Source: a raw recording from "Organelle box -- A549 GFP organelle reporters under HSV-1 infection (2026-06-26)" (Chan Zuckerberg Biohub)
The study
Live human lung adenocarcinoma A549 cells, each well carrying one GFP-tagged organelle marker, are left uninfected or infected with mCherry-tagged herpes simplex virus 1 at MOI 3 and imaged by spinning-disk confocal. With this marker there are 9 uninfected fields (well A1) and 32 infected fields (wells B1, C1).

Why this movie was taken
It is an uninfected control in a collection made to compare organelles with and without infection. Top left: GFP-tagged NPM1, a nucleolus marker (maximum projection, which may not span the whole cell depth). Top right: label-free phase, one plane, reconstructed from brightfield. Bottom left: the virus's mCherry channel, one plane. Bottom right: Hoechst (DNA), one plane. There are only 7 frames, at 0, 3, 6, 9, 12, 15 and 18 h after virus was added to the infected wells; no virus was added here. Scale 0.352 µm per pixel. Cells can move, divide or detach unseen between frames. Fluorescence is reduced in size, shown at gamma 0.7 with fixed contrast, and bright parts can saturate. Bleaching, drift and focus are not corrected. Fields of one well may overlap and are not independent replicates. Nobody chose this field for what it shows.

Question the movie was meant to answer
Without virus, do the NPM1 signal, nuclei, cell shape and cell number change over 18 h, and if so how?

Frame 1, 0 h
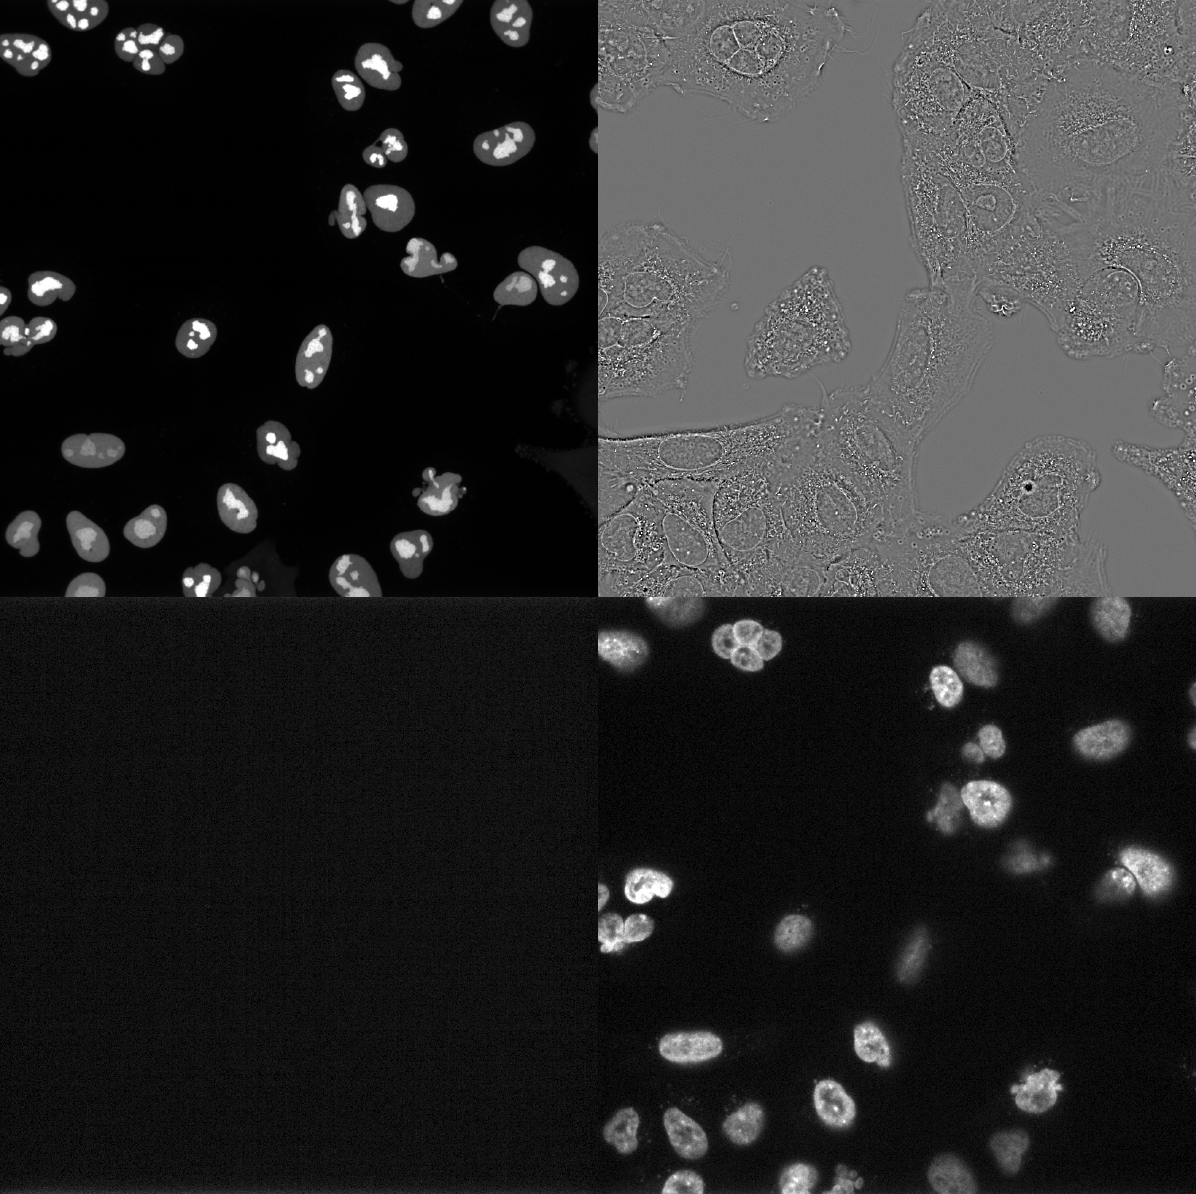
These A549 cells are making ribosomes in nucleoli, which form around active rDNA. NPM1 concentrates in the outer granular component, where its pentamers bind rRNA and ribosomal proteins (PMC5827731) and help assemble subunits; a smaller mobile pool fills the nucleoplasm. In other work, HSV-1 infection remodels nucleoli and redistributes NPM1 (PMC3019417), so this uninfected well tests how much nucleoli, nuclei and cell number change on their own over 18 h.

At 0 h nearly every nucleus keeps NPM1 in one to several compact, irregular bodies over a dimmer nucleoplasm, the pattern of intact interphase nucleoli. NPM1 level differs between cells, probably through unequal expression of the tagged protein. The cells are flat and spread in islands, with about a quarter of the field still bare. No mitotic chromosomes are visible, but two cells cut by the right edge hold NPM1 throughout their cytoplasm, one with a blebbing margin; they may have just divided, though their nuclei lie out of view. The mCherry channel shows no signal above background, as expected without virus.

The baseline is not uniformly healthy. One large cell holds a cluster of nuclear lobes or several small nuclei, another nucleus is blebbed with small satellites, and fine NPM1-positive threads run between two separated nuclei, perhaps a bridge left by an earlier division, although Hoechst shows no DNA along them in its single plane. A cell at the lower edge has several NPM1-bearing nuclear fragments and a cytoplasmic pool, perhaps a recent faulty mitosis. Abnormal nuclei here cannot be blamed on infection.

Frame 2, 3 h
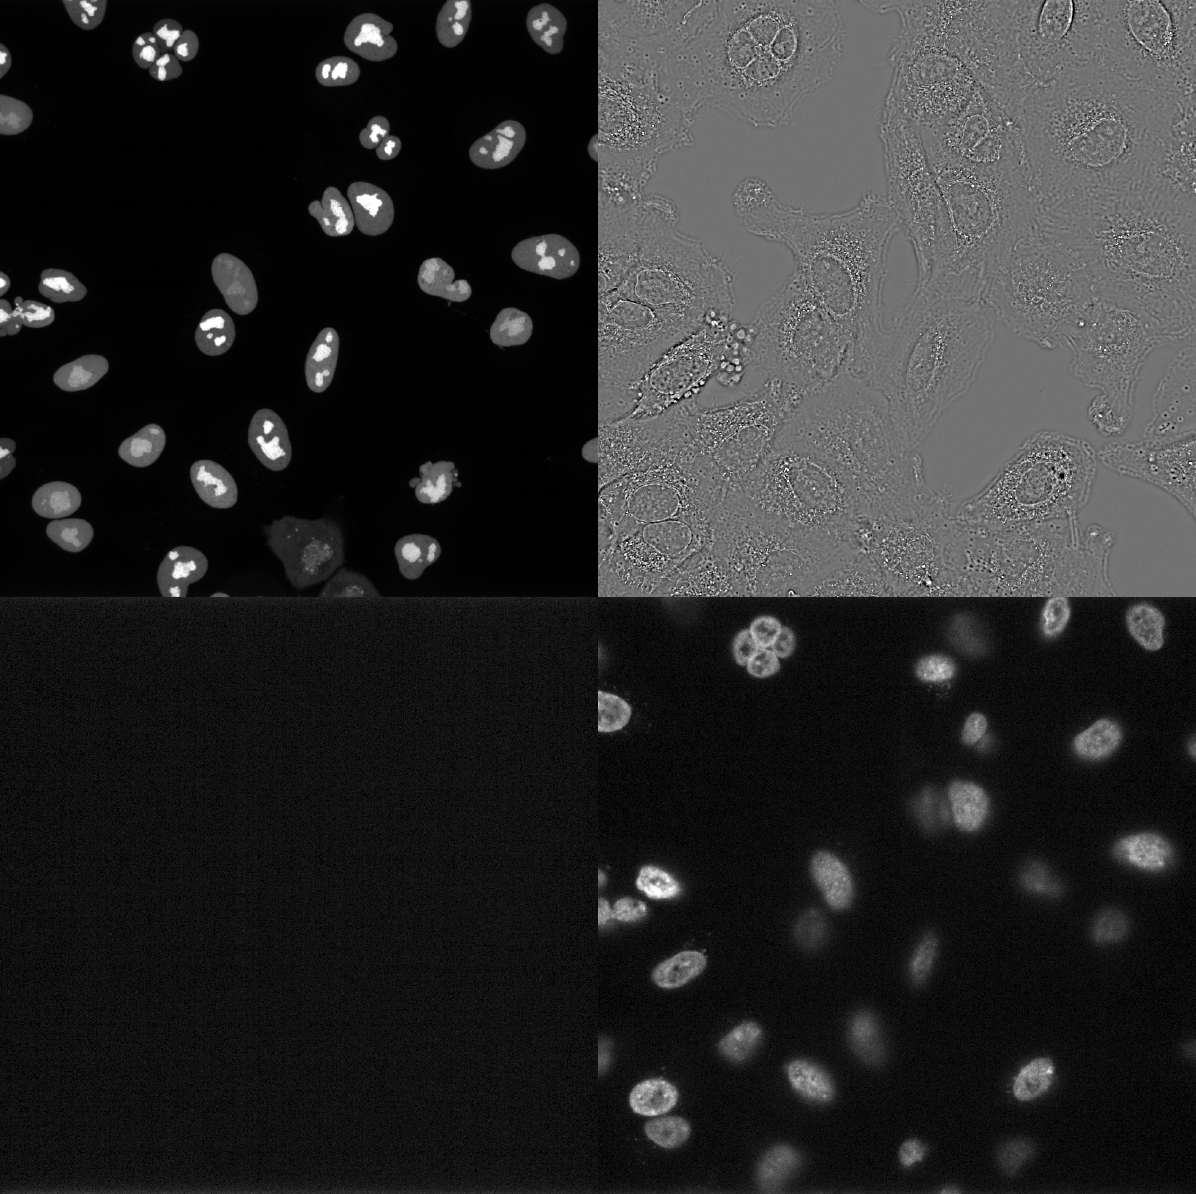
Most cells keep their nucleolar organization over these 3 h while they migrate and reshape, and one has probably divided. Near the lower edge, two neighbouring cells hold NPM1 throughout their cytoplasm and only fine nuclear granules, with small, compact chromatin in the one fully in view. They lie where a single large nucleus with intact nucleoli was seen at 0 h and is now missing, so they are probably its daughters, caught while NPM1 is returning to re-forming nuclei; envelope rupture would not explain the replacement of one nucleus by two. The fragmented cell nearby has mostly left the field, leaving only faint cytoplasmic NPM1. At the right edge, the cytoplasmic NPM1 seen at 0 h is gone and a nucleus there holds the signal, as expected if those cells were leaving mitosis.

Elsewhere NPM1 still sits in compact, irregular bodies, so the nucleoli remain assembled. The formerly isolated cell now touches a neighbour with weak NPM1 signal, perhaps the elongated cell from the lower island crossing the gap, though 3 h gaps leave identity uncertain. Bare area has fallen to about 12% of the field. One left-hand cell is narrow and carries a cluster of blebs at one end, yet its nucleus and nucleolus look intact, so retraction is as likely as early death.

The multilobed and blebbed nuclei persist, but one lobed nucleus is now a smooth oval, so some deformation is probably reversible. The threads between the two separated nuclei have mostly faded. No mCherry signal appears.

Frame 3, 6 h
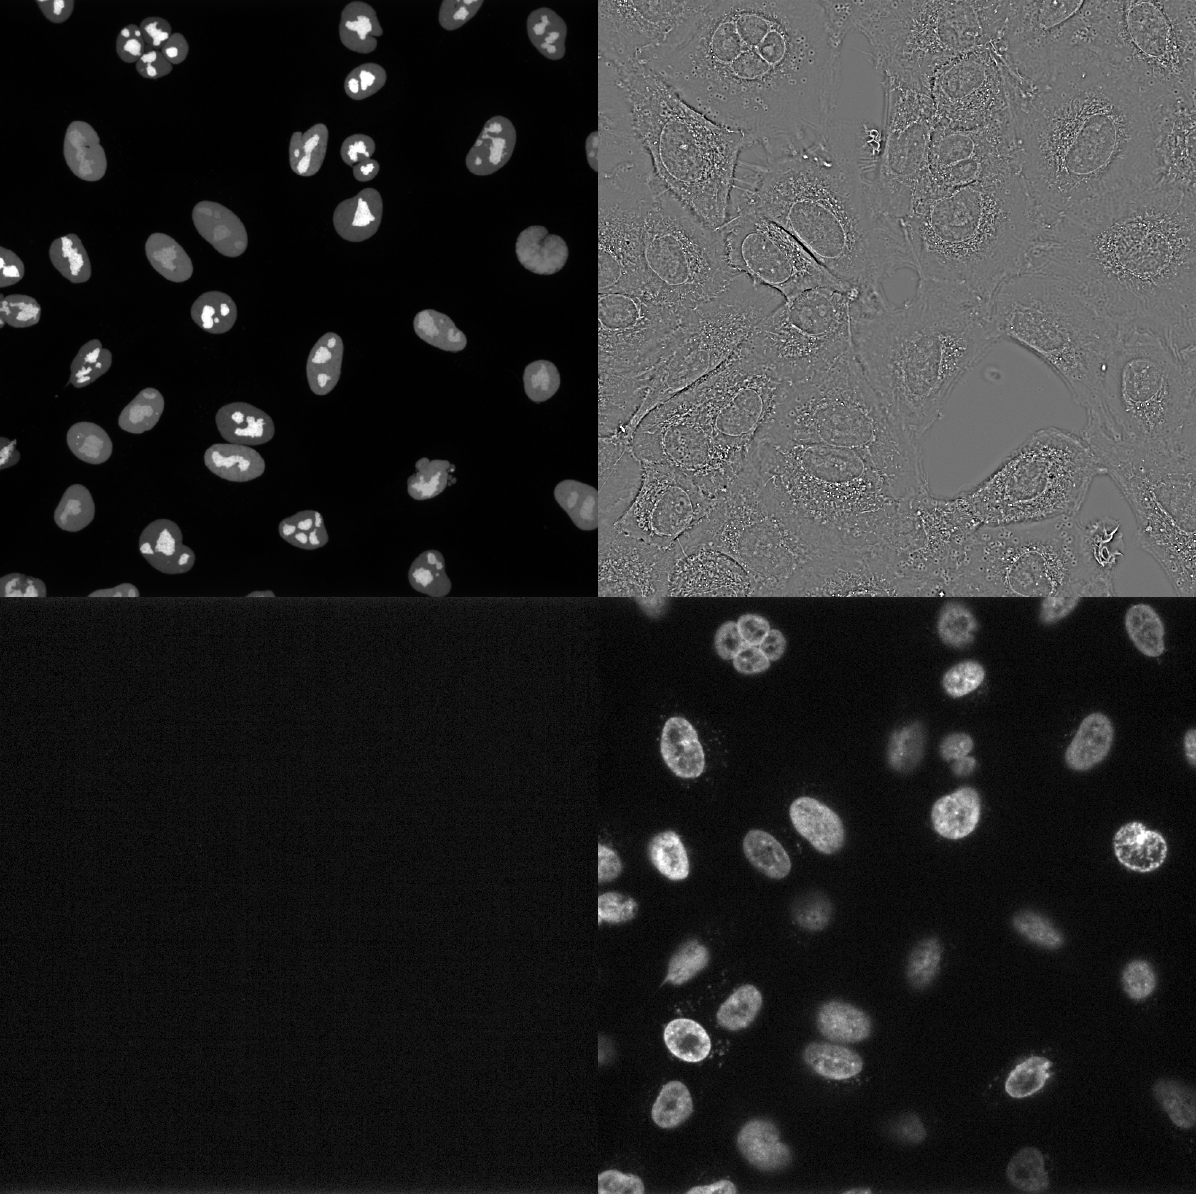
The most informative change is near the lower edge, where a cell that had NPM1 throughout its cytoplasm at 3 h is now probably the nucleus holding about five compact NPM1 bodies, with no visible cytoplasmic pool. It has apparently re-imported NPM1 and rebuilt nucleoli within 3 h. That fits a new daughter cell, since several small nucleoli are typical of early G1, before they fuse into fewer, larger ones.

A right-hand nucleus is doing the reverse. Its bright nucleoli have given way to nearly uniform NPM1 while Hoechst shows clumped chromatin, although the cell is still spread. Late prophase is likely, as mitotic kinase activity stops rRNA synthesis (PMC4449194) and nucleoli disassemble; early death is less likely.

Elsewhere nucleoli persist as cells migrate and spread, cutting the bare area from about 12% to 4% of the field. This early closure owes more to spreading and migration than to division, because the number of nuclei has risen only slightly since 0 h. The left-hand cell's blebs are gone, and a bilobed nucleus is now more oval. The multilobed and blebbed nuclei persist, and mCherry remains absent.

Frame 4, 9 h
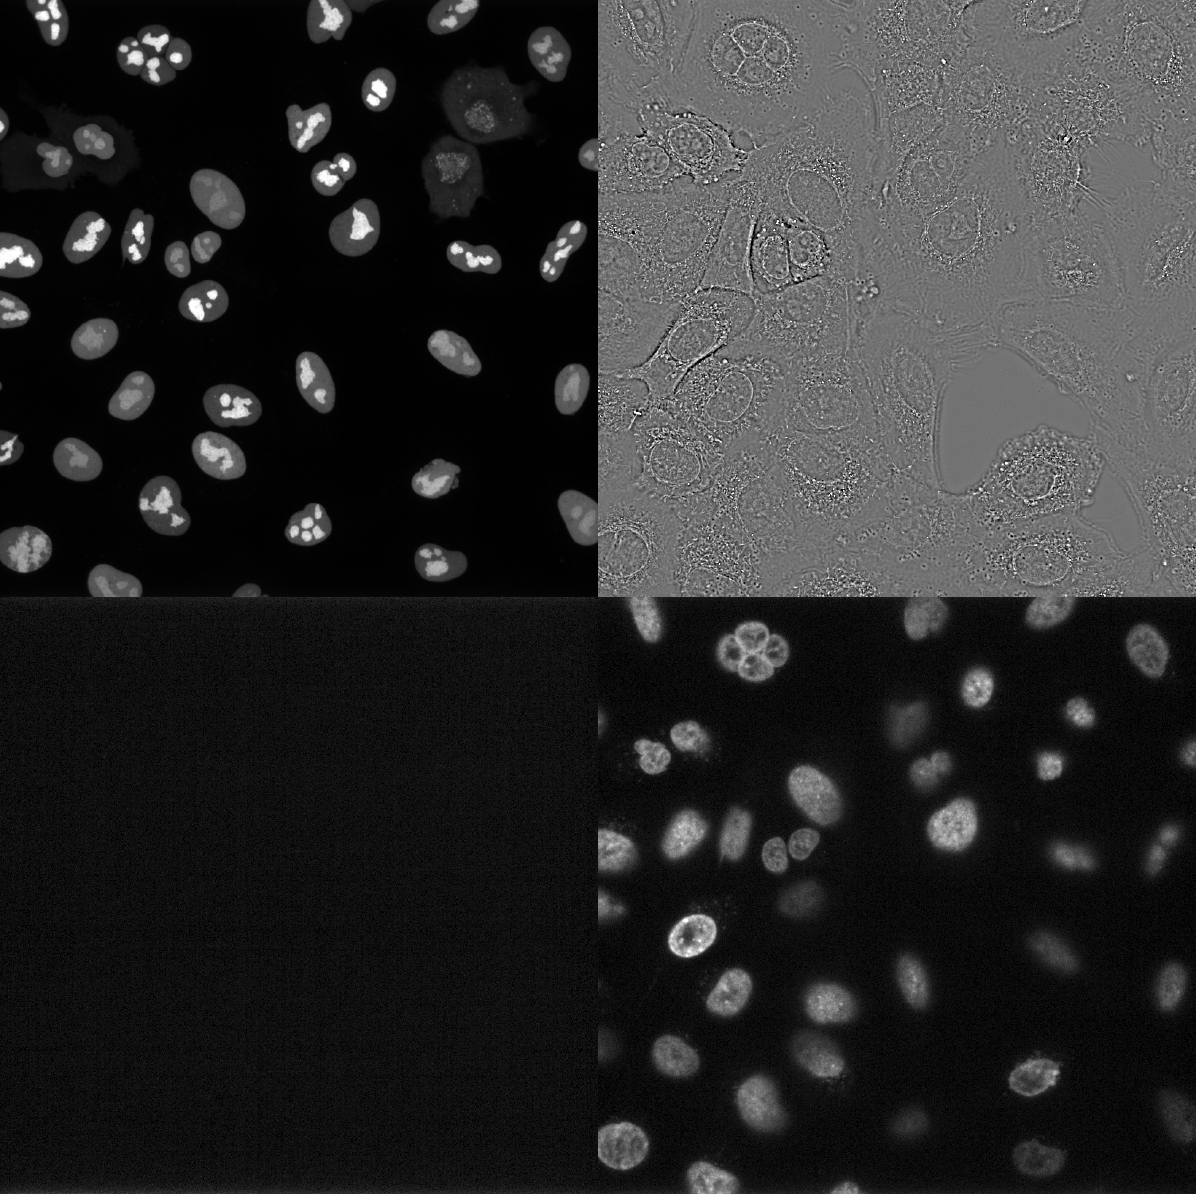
Several of these cells have divided, raising the cell number. Four neighbouring nuclear pairs now occupy the positions of four single nuclei seen at 6 h, including the suspected late-prophase nucleus on the right. Its two probable daughters have bright nucleoli again, as expected if it was in prophase rather than dying.

The pairs seem to capture stages of mitotic exit. The upper-right pair is probably youngest, with small, compact chromatin, NPM1 throughout the cytoplasm and only fine nuclear granules, probably prenucleolar bodies. The upper-left pair has rebuilt nucleoli but keeps a faint cytoplasmic pool. The other two pairs have no visible pool, as expected once NPM1 is re-imported and rRNA synthesis resumes. The order suggests that nucleoli begin to re-form before the last cytoplasmic NPM1 has been imported.

A large lower-left nucleus with ragged NPM1 and coarse chromatin may be approaching mitosis. Non-dividing cells keep their nucleoli, the multilobed and blebbed nuclei persist, and mCherry remains absent.

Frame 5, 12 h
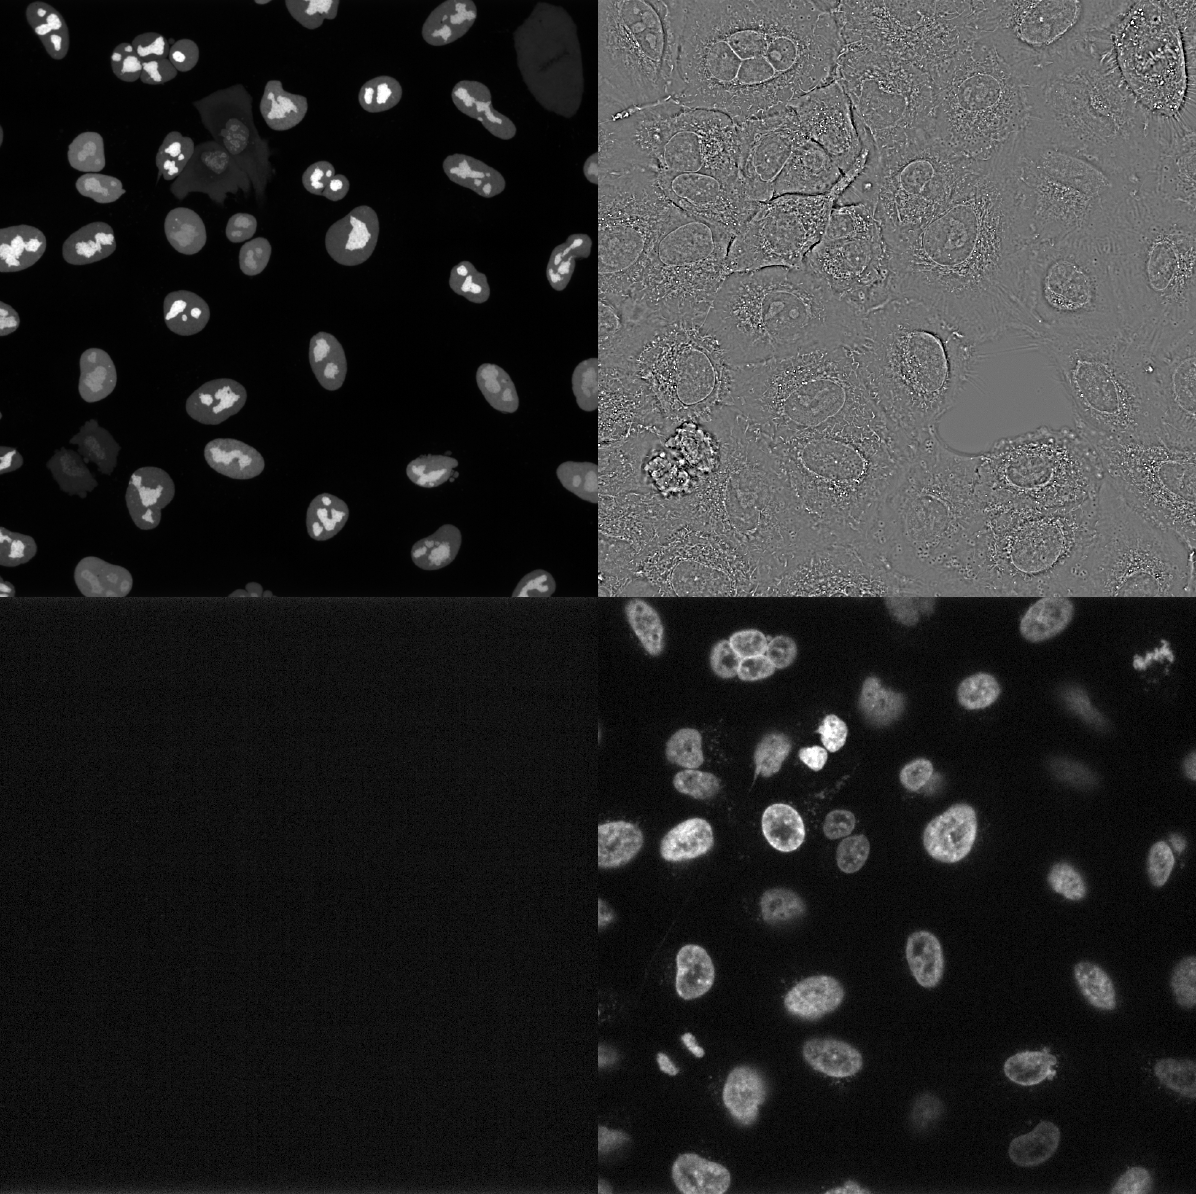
The population is still cycling, and three cells are caught at successive steps of nucleolar disassembly and rebuilding. The upper-right cell is in late prometaphase or metaphase: its nucleoli are gone and NPM1 is diluted through the cell, leaving a dark bar where the chromosomes lie. Its ragged plate suggests chromosomes are still aligning. A rounded, blebbing lower-left cell is in late anaphase or telophase, with two parallel chromatin bars between which it is pinching. Further along, a new pair in the upper left has compact chromatin, fine NPM1 granules and a lingering cytoplasmic pool. The large, weakly labelled nucleus nearby at 9 h is its probable parent.

The upper-right pair has progressed as expected from 9 h, with elongated nuclei, compact nucleoli and no visible cytoplasmic NPM1, so rebuilding takes at most a few hours. The upper-left pair has also probably cleared its pool.

Non-dividing cells keep their nucleoli, the multilobed and blebbed nuclei persist, and the gap narrows as cells spread. mCherry stays absent.

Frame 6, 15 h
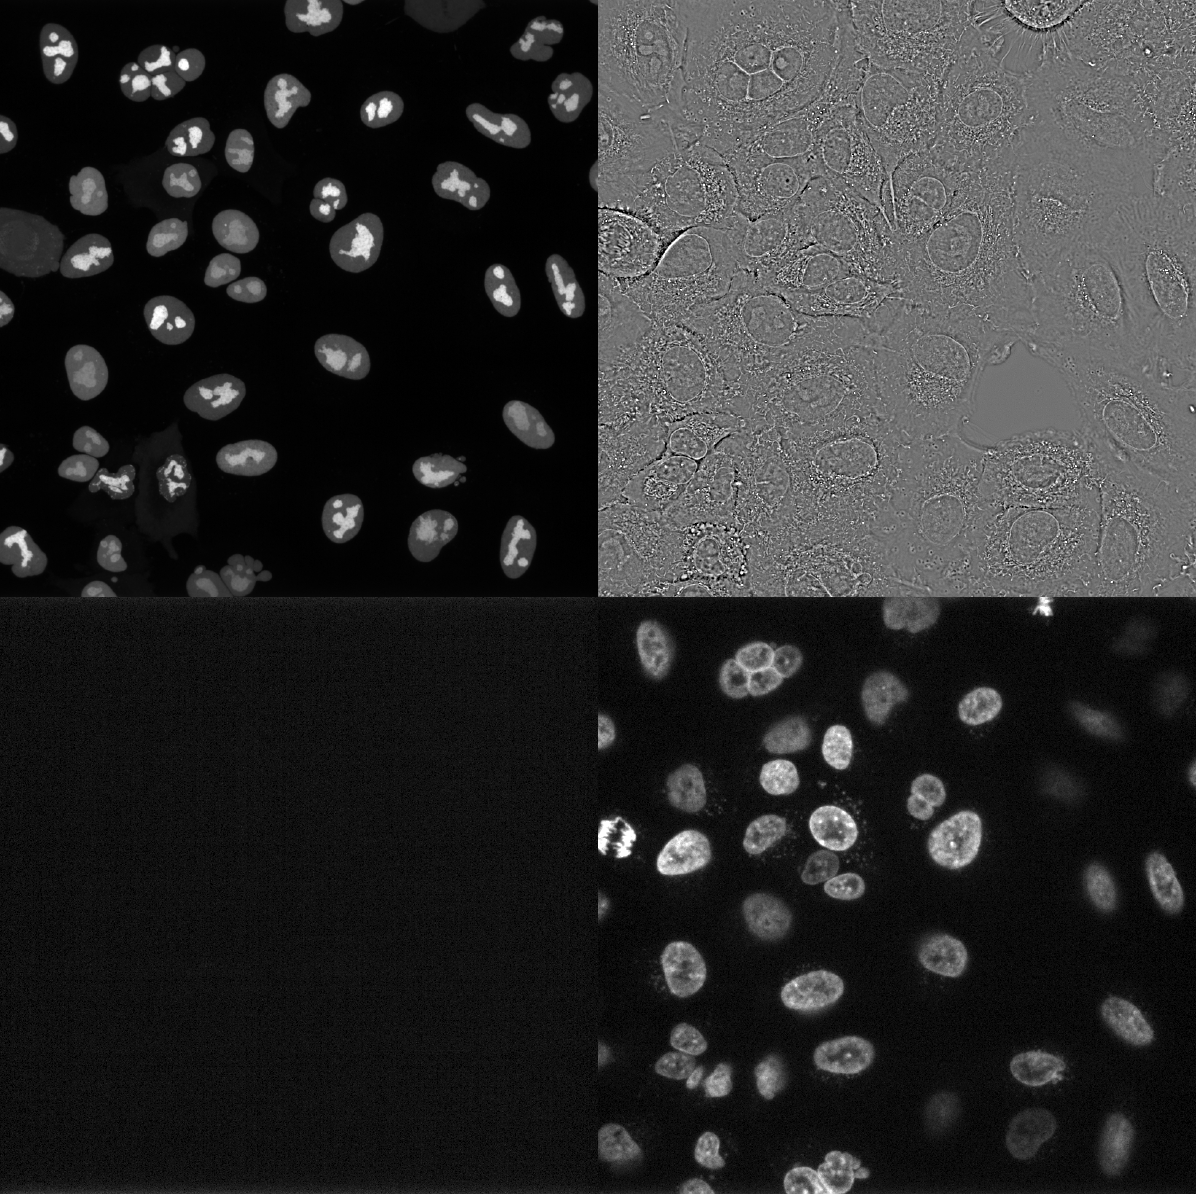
The cells have completed the divisions caught at 12 h and begun new ones. The upper-right metaphase cell is now probably two nuclei with several compact nucleoli and no obvious cytoplasmic NPM1, so chromosome segregation, nuclear re-formation and nucleolar rebuilding all fit within 3 h. The lower-left telophase pair and the younger upper-left pair have also regained nucleoli, though faint NPM1 lingers in the cytoplasm around the latter.

Two further divisions have happened unseen in the lower left since 12 h. A large lobed nucleus has been replaced by two smaller ones, its probable daughters. Their ragged, bright NPM1 bodies, peripheral granules and cytoplasmic pool suggest nucleoli still fusing and importing protein. Just below, a single nucleus has probably become two with compact nucleoli and a fainter pool; one of these cells is still contracted and blebbing as it respreads, and a tiny NPM1-positive body between them may be a micronucleus.

Two more rounded cells, at the left and top edges, have dispersed NPM1 around condensed chromatin; the left one's two parallel masses, still joined by strands, fit early anaphase. Elsewhere interphase nucleoli persist and the gap shrinks further. Multilobed and blebbed nuclei remain, including one now more fully visible at the lower edge, and mCherry stays absent.

